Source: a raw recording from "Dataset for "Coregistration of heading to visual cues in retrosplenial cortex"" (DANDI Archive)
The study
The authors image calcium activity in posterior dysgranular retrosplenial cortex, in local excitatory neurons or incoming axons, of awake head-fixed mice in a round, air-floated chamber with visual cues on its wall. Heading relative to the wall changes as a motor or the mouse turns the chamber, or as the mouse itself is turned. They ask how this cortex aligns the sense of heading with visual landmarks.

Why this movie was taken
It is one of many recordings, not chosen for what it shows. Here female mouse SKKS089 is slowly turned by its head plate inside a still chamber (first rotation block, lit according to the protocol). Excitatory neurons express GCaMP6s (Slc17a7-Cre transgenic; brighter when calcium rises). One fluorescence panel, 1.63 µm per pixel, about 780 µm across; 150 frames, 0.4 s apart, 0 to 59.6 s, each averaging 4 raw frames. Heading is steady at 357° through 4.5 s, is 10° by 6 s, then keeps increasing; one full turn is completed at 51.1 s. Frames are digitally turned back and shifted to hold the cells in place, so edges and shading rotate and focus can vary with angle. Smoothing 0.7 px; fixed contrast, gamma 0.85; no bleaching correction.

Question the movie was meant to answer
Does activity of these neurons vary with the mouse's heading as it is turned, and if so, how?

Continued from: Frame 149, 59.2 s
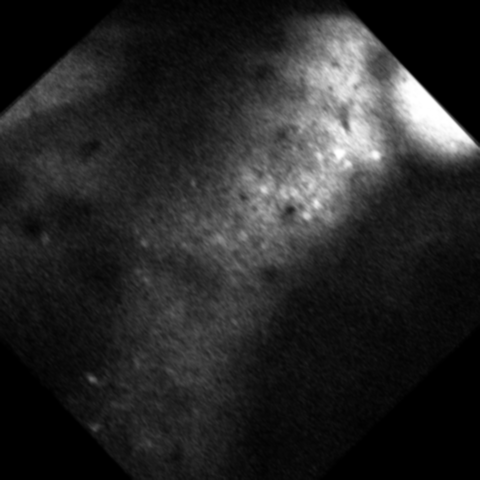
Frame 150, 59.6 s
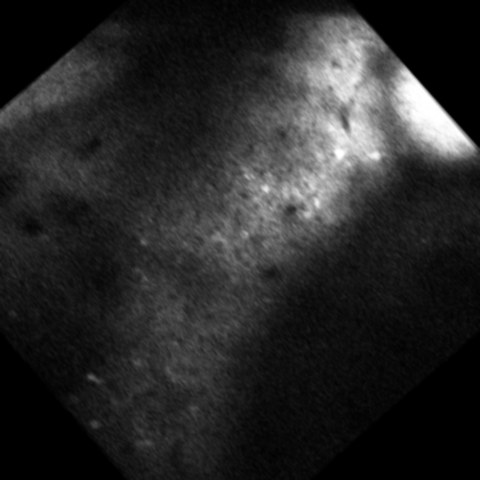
The two strongest central-band neurons, one below the slit-like vessel and one at the dark edge near the bright patch, hold their calcium signal over this last step of about 2°. They have now been bright for over two seconds, which still favours sustained spiking.

The other changes are probably mostly focal. A small soma just below the first cell weakens within 0.4 s, and one beside the round vessel softens slightly. Meanwhile the slit-like vessel and a vessel higher in the band sharpen, and several fine spots and short processes, probably small somata or neurites, appear together in the lower cluster. The earlier brightening beside the round vessel had already lasted about two seconds, so this small loss does not undo it.

Overall, the movie shows cells differing in when and how long they are active during rotation. Over the 47° revisited, one early bright soma was active again but most cells from the first pass were not, although the vessels look much alike. That gives little support to strict heading locking, yet one short overlap cannot exclude unreliable or broad tuning. Since focus and brightness themselves change with angle, and turning speed varies, repeated turns with matched cells are needed to separate heading from time, arousal or self-motion.

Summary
Excitatory retrosplenial neurons combine visual, head-direction and self-motion input. Their spiking admits calcium, which GCaMP6s reports with a lag and slow decay. Some cells were already active while the mouse sat still, so rotation did not start all the activity. From about 5 s, activity passed among cells as the mouse turned, and central-band cells rose and faded at different times through 19.2 s. At 19.6-20.0 s a set of lower somata came into view together, and they were lost together by 44.8 s (about 110-305°). Within that time neighbours still traded activity. The diffuse glow around them rose about fivefold to a peak near 180° and fell back by 48 s, so tilt and shading that turn with the field probably set when this region was visible. Brief upper-band transients peaked near 34 s. One round central soma stayed bright from 28.4 to 44.8 s (about 120°), and its site, reduced to a thin streak, stayed bright until about 52 s. After the full turn at 51.1 s, the soma of the early bright pair was active again, with mostly different cells around it.

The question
The movie answers this partly. Activity does vary during rotation, cell by cell: some transients last a few seconds (7-10 s, 33-36 s), others span about 120° (28.4-44.8 s), and neighbours change oppositely while vessels stay fairly steady (10.8-19.2 s, 36.8-39.6 s). Heading was not shown to be the cause. Over the 47° revisited, the soma bright at 0-6.4 s returned at 51.2-56.4 s, but it was also bright at many other headings. Of 31 sites active at 5.2-10.4 s, only 5 were active again at 52-59.6 s, close to the 3 expected by chance, although vessels were well aligned. Optics do follow heading: background patterns recorded more than 20 s apart were most alike at the same heading (correlation 0.50) and least alike at opposite headings (0.31). In a recording of this mouse with the chamber turned instead, they were equally alike at all headings (0.49). Focus and shading could therefore imitate tuning.

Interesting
1. Two central-band sites are active for long or repeatedly: one across about 120°, and the pair's site at 0-6, 14-25, 33-35, 38-48 and 51-56 s. They could carry broad, multi-peaked or heading-independent signals. In other mice, tuning to angular head velocity is common in this cortex during passive turning [PMC8823706], and speed here varied from about 5 to 11° per second. I am fairly confident of the persistence, less that each site is one cell. Turns in both directions at several speeds, with pupil tracking and a stationary control, could separate these.

2. Close neighbours change oppositely (22.8-23.6 s, 48.4-50.0 s). Nearby cells may receive different inputs, without a smooth local map of heading. I am moderately confident. Matched-cell tuning compared with distance between cells, after neuropil subtraction, would test this.

3. Lower somata dominate at about 110-300° and the central band at other headings. This looks regional, but the glow's smooth once-per-turn rise and fall makes an optical cause likelier than a difference in input. Labelled vessels with a reference volume, as used to correct depth shifts in visual cortex [PMC7318612], repeated in darkness and with rotated wall cues, could decide.

